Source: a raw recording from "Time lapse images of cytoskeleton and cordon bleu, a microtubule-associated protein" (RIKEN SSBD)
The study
The authors ask how microtubules affect condensate formation and actin assembly by the actin nucleator Cobl (cordon-bleu) at epithelial junctions. The collection combines live-cell confocal and FRAP movies with cell-free assays using purified proteins.

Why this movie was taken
It is the cell-free half-FRAP experiment, in which only part of one condensate is photobleached so that bleached and unbleached parts can be compared. There are no cells. Grey is purified FLAG-EGFP-tagged full-length mouse Cobl, 1 µM; no actin or microtubule channel is shown. Laser-scanning confocal, single panel, 29 frames. Frames 1-5 are pre-bleach; the bleach falls between frames 5 and 6, on the right side of the condensate (both inferred from the images). Times run from 0 to about 274 s using the header interval of 9.77 s, probably a mean that includes the bleach pause; per-frame times are unknown. The view is cropped to 3.2 x 3.1 µm and enlarged 4x (0.0082 µm per pixel; acquired at 0.033), so fine grain is not real detail. Contrast is fixed and linear. There is no drift correction, so position shifts may not be biological.

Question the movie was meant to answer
After part of a Cobl condensate is bleached, how does EGFP-Cobl fluorescence in the bleached and unbleached parts change over time, if at all?

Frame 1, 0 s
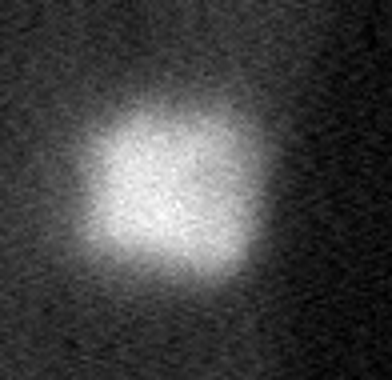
Purified EGFP-Cobl has gathered into a dense condensate about 1.5 µm across, surrounded by a much dimmer solution that probably contains dilute Cobl. Cobl is an actin nucleator: in other work, its WH2 domains bind actin monomers and help them start a filament. Much of the protein is predicted to be disordered, and many weak contacts between such chains probably hold the condensate together. With no cell present, any mobility seen here must come from the protein and its buffer.

Half-bleaching will test how freely those molecules move. If Cobl mixes inside the condensate, the bleached side should brighten as the unbleached side dims. If it exchanges mainly with the solution, the bleached side should recover with little matching loss. If the contacts are long-lived, the boundary should persist.

The condensate is still unbleached, and Cobl fills it without a hollow core or separate clumps. Its outline is squarish, with a bulge at the lower right, rather than round; this may reflect incomplete relaxation after smaller condensates merged, or a gel-like interior, but one blurred frame cannot decide. The right side is already slightly dimmer, as is the solution beside it, so later comparisons need this uneven baseline.

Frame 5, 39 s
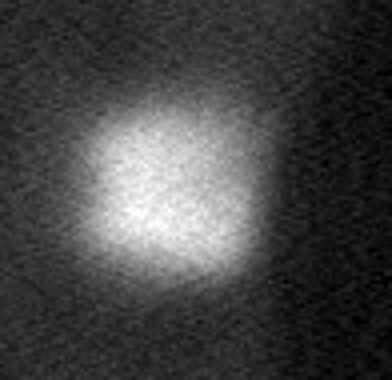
The condensate holds steady before the bleach: Cobl neither visibly joins nor leaves it in net amount, as its size and overall brightness barely change over 39 s. Molecules could still be swapping in and out at equal rates, which uniform labelling cannot reveal. Routine imaging also causes little overall fading, so a large drop on one side at the next step can be attributed to the bleach.

The squarish outline and lower-right bulge persist through all five frames, so the shape noted earlier was not a momentary distortion. In other systems, runny protein droplets this small round up within seconds. Here the Cobl contacts may therefore rearrange slowly, making the interior very viscous or gel-like, although sticking to the glass could also pin the outline.

The upper-right part looks slightly dimmer in the last two frames. This could be a small tilt or focus change rather than lost Cobl, and it makes this latest frame the better baseline for that side.

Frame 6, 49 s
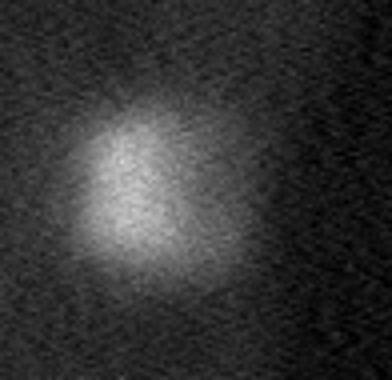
The bleach has darkened EGFP on the right side of the condensate, leaving two labelled populations whose mixing can now be followed. The Cobl itself has probably not left: bleaching destroys fluorescence, not the protein. The right side keeps about a third of its signal above the solution level, which still traces the old outline, including the lower-right bulge; this remainder may be unbleached Cobl, blur from other depths, or molecules that have already moved in.

The unbleached left side has also dimmed, by roughly a fifth, least at its outer edge and most toward the bleached half, so the brightness grades across nearly the whole condensate rather than meeting at a sharp boundary. Two explanations fit. Bright and bleached Cobl may have begun swapping across the boundary during the unrecorded time between the bleach and this frame. Alternatively, the bleaching beam, which is wide relative to a 1.5 µm condensate, may have spilled over and bleached part of the left side directly; a focus change could add to the dimming. One post-bleach frame cannot separate these.

Even so, the strong contrast that remains shows that Cobl had not fully mixed by this frame. Recovery should be judged from here, using both sides' new levels.

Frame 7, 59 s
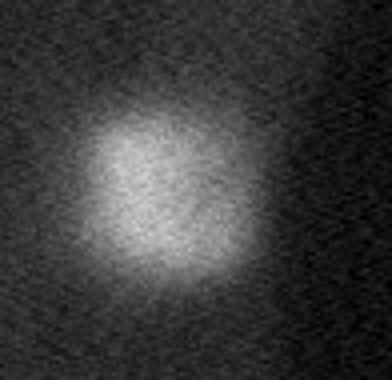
Fluorescent Cobl has appeared across the bleached side within about one frame interval: the right half regains nearly half of the signal the bleach removed and is well lit out to its old edge, including the lower-right bulge. It remains dimmer than the left, so replacement is incomplete. The upper right looks dimmest, but it was already dimmer before the bleach, and relative to that baseline it recovers as far as the lower right.

The pattern says something about the route. Cobl diffusing in from the left should refill the boundary first and drain the left by a similar amount. Instead the recovered fraction is nearly the same from beside the boundary to the far edge, and the left loses only a few percent at its outer margin, far less than the right gains. Some internal mixing may be present, but most of the gain probably comes from solution or from parts of the condensate above and below; EGFP recovering from a reversible dark state could also brighten the whole bleached side. A focus change alone fits poorly, because it should have brightened the left too.

If the returning signal is newly arrived protein, many Cobl contacts must break and re-form within seconds, which weakens my earlier suggestion of a gel-like interior; surface pinning may better explain the persistent squarish outline.

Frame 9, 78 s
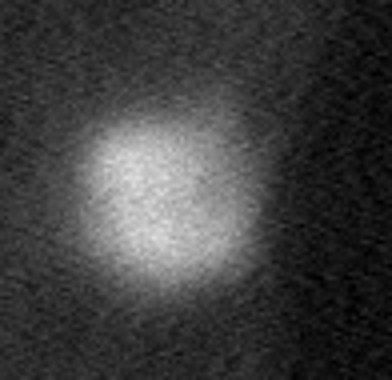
Cobl keeps replacing bleached with fluorescent molecules, but more slowly than in the first interval after the bleach: the bleached side climbs from about 70% of its pre-bleach signal at 59 s to about 80% at 78 s. The lower right now blends almost smoothly into the left. The upper right still looks darker, but measured against its own dimmer pre-bleach level it has recovered just as far as the lower right, so nothing yet singles it out as a slow region.

The left side brightens too, by several percent, which is informative: internal mixing should drain it. Fluorescent Cobl probably enters from solution or from parts of the condensate above and below, offsetting any loss to the right. A focus change could also raise both sides together, especially as the condensate's position shifts slightly. A shallow left–right gradient persists, so internal mixing has not erased the difference between the halves.

The outline looks rounder at 78 s, hinting at fluid relaxation, but one frame cannot exclude a different optical slice.

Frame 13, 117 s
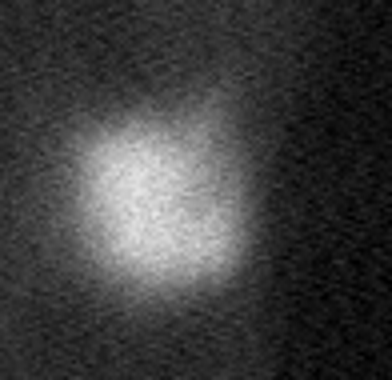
Exchange of bleached for fluorescent Cobl has slowed to a small, gradual gain. From 78 to 117 s, the lower right fills in until it nearly matches the left. The left side shows no sustained dimming, so the frames continue to favour supply from solution or from other depths of the condensate over a simple left-to-right transfer, though focus changes could hide a small loss. A fast early rise followed by this slow phase would fit two Cobl populations, one exchanging readily and one held by longer-lived contacts.

The upper right now parts company with the lower right. It keeps pace until about 88–98 s, then stops gaining and dims slightly by 117 s. A pool that exchanges slowly would lag but should not lose fluorescence, so this corner is more likely thinning or leaving the focal plane than waiting for replacement. A faint spur there, already hinted at 78 s, stands out more now and fits such a change in shape or slice.

The squarish outline has returned, so the rounder shape at 78 s was probably not fluid relaxation. Pinning to glass or slow internal rearrangement both remain possible.

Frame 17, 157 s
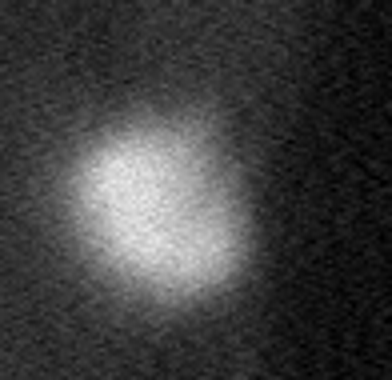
Cobl exchange has slowed to a creep: between 117 and 157 s the left side and the lower right each gain only about 3–5% of their pre-bleach signal, and the lower right stays close to the left. Molecules are probably still swapping, but once bright and bleached Cobl are similarly mixed on both sides, exchange hardly shows. The upper right does not share the gain clearly and, if anything, dims further.

A long-lived, immobile Cobl fraction should leave a deficit across the whole bleached side. The lower right's near match therefore argues against a large held fraction there, and weakens my two-population reading at 117 s. The upper right is more likely thin or partly out of the focal plane, since slower exchange or deeper bleaching would not make it lose signal.

The condensate gradually looks more oblong, stretched from upper left to lower right as its upper-right shoulder recedes. The spur persists through 147 s, then softens. Fluid relaxation should round the outline instead, so slow tilting or a changing optical slice is the likelier cause.

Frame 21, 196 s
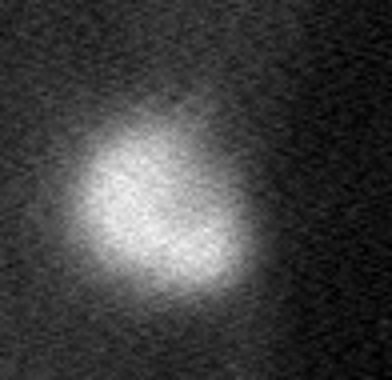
The two parts of the bleached side now change in opposite directions: from 157 to 196 s the lower right gains roughly 13% of its pre-bleach signal, most of it by 176 s, and reaches the left's level, while the upper right dims further. The left gains about 5% and still shows no matching loss, which again favours supply from solution or other depths over simple left-to-right transfer. Exchange could brighten the lower right, but it would not dim its neighbour, so part of both changes probably comes from the condensate tilting or its slice changing.

The full match at the lower right further weakens the case for a large immobile Cobl fraction there. From 166 s that region reads as a rounded lobe, with a dim wedge cutting in from the upper right. Because the wedge forms after this corner had already regained most of its baseline signal, it is probably thinner or out-of-focus material rather than Cobl that was never replaced. The bean-like outline could reflect two condensates that never fully fused, but no fusion was seen, and tilting could produce the same shape.

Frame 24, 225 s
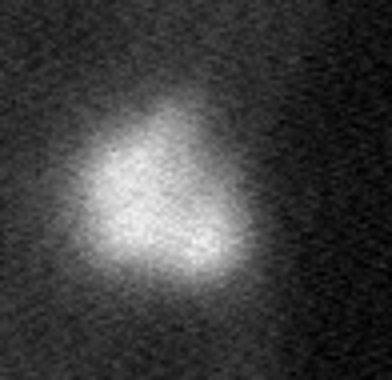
Exchange of bleached for fluorescent Cobl no longer produces a clear net change: from 196 to 225 s the lower-right lobe stays as bright as the left, and neither side gains or loses beyond flicker. Labelled and bleached molecules are probably well mixed in these two regions, although ongoing exchange is now invisible. The dim wedge at the upper right persists.

What changes is the shape of the condensate. A bulge at its top strengthens step by step from 206 s, drawing the outline toward a three-cornered form, while the lower edge flattens between the two bright lobes. Surface tension in a freely flowing droplet should pull such corners in, so this is not simple rounding. Rolling or tilting of an already irregular condensate could bring the bulge into the focal plane; a small neighbouring condensate joining it is possible, but no separate body is seen approaching. The bulge may be the spur I saw soften after 147 s, which would make that spur a lasting feature passing in and out of focus.

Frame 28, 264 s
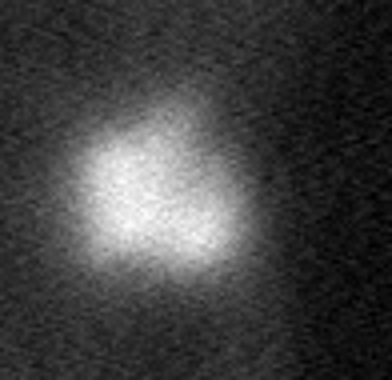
Cobl in the bleached lower-right lobe stays at its exchange plateau from 225 to 264 s, while the left side gains another 5% or so, returning to about its pre-bleach level. Bleached Cobl on the left may still be swapping for bright molecules from outside the plane, though a small tilt or focus change could do the same. With the label this evenly shared, the movie can no longer show how fast molecules swap. The dim wedge at the upper right also persists. Since this corner once recovered along with the lower right and then lost signal, the wedge probably marks thinner or out-of-focus material rather than bleached molecules still waiting to be replaced.

The shape stays irregular. The top bulge narrows into a spur whose brightness and height hold within flicker, and the lower edge keeps a shallow notch between the two lobes. A small fluid condensate that had just merged should be drawn into the body, so the fusion I allowed at 225 s looks less likely; tilt or focus drift fits better. Mobile molecules and an outline that does not round up can coexist if the surface is pinned or the network relaxes slowly.

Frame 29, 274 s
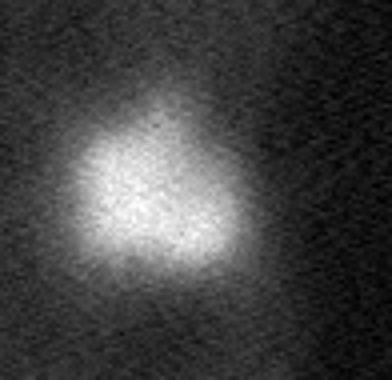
Cobl shows no further net exchange in this last interval: the left side and the bleached lower-right lobe remain similarly bright, and neither changes beyond flicker. The dim upper-right wedge and the top spur also persist. The whole condensate shifts slightly, which fits drift or tilt better than reshaping.

Over the movie, most Cobl in the lower right proved replaceable: about half of the lost fluorescence returned within the first interval after the bleach, and the rest crept up over roughly two minutes. The unbleached side never showed a matching loss after the first post-bleach frame; it climbed back to about its starting level, and the plane as a whole rose from a little over half to about nine-tenths of its pre-bleach signal. Internal mixing cannot add signal, so supply from solution or other depths probably contributed, though focus changes and reversible EGFP dark states prevent a firm split between routes. Cobl contacts therefore seem to turn over within seconds to minutes, even though the condensate never rounds up.

The upper right is unlikely to hold a large slow pool: it recovered in step with the lower right until about 88–98 s and dimmed only afterwards, as the shape changed. Thinner or out-of-focus material explains that better, although one plane cannot prove it.

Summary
Purified EGFP-Cobl forms a dense condensate about 1.5 µm across, surrounded by a dimmer solution and probably held together by many weak contacts between flexible chains. From 0 to 39 s its brightness and squarish outline stay nearly steady. By 49 s the bleach has darkened the right side to about a third of its signal above solution and dimmed the left by roughly a fifth.

By 59 s the right side has regained nearly half of what it lost, evenly from the boundary to the far edge, so bleached Cobl there is probably being replaced by fluorescent Cobl. Recovery then slows. The lower right nearly matches the left by 117 s and matches it by 196 s. The upper right recovers equally well relative to its own dimmer baseline until about 88–98 s, then dims as the shape changes. The left side brightens too, reaching about its pre-bleach level by 264 s. Signal in the imaged plane rises from a little over half to about nine-tenths of its pre-bleach value. Mixing within a half-bleached plane cannot do that, so supply from solution or other depths probably contributes, unless focus changes or reversible EGFP dark states explain it. The condensate never rounds up. After about 200 s it looks three-cornered, with a spur at the top, probably through tilt or focus drift.

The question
Partly answered. Fluorescence on the bleached side clearly recovers: about half of the loss returns between 49 and 59 s, and the lower right creeps up until about 196 s, then matches the left (225 and 274 s). The upper right rises in step with it at first, then loses signal.

The unbleached side drops between 39 and 49 s, which may reflect beam spillover, focus or rapid mixing. After that it loses at most a few percent at its outer edge by 59 s, then regains brightness (117, 157 and 264 s) as its neighbour recovers. In other work, coacervates that mix internally with little outside exchange lost up to half the signal of their unbleached half (PMC9758202); no such loss follows 49 s here, though an earlier one could have been missed. Cobl is therefore probably mobile, with much of the supply from outside the plane, but the movie cannot apportion internal mixing and outside supply. Unknown frame times, shifting shape and focus, and a single condensate also prevent a reliable rate or mobile fraction.

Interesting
1. Both sides brighten after the bleach, and the bleached side recovers evenly rather than from the boundary inward. Cobl from solution or other depths may replace bleached molecules, or net growth may add Cobl; GFP can also return from a reversible dark state (PMC4169462). Moderately sure that internal left-to-right mixing is not the main route; unsure which other source is. Bleaching whole condensates with z-stacks, then repeating after diluting the solution, would separate internal mixing from exchange, and fixed condensates would expose reversible dark states.

2. Replaceable Cobl coexists with an outline that never rounds up. Molecules may move through a slowly relaxing network, or the surface may be pinned to glass. The irregular shape is clear; its cause is not. Passivated glass, fusion assays or optical-trap stretching could distinguish these.

3. The upper right first recovers with the lower right, then dims from about 98 s while the lower right keeps gaining; a spur appears nearby by 117 s, with a similar one at the top later. Slow exchange would not reverse a recovery, so thin or out-of-focus material is likelier; an incompletely fused particle is possible. Moderately confident that this is not a slow pool, less so of the cause. A second Cobl label left unbleached, imaged in z-stacks, would show whether protein is missing there or only fluorescence.

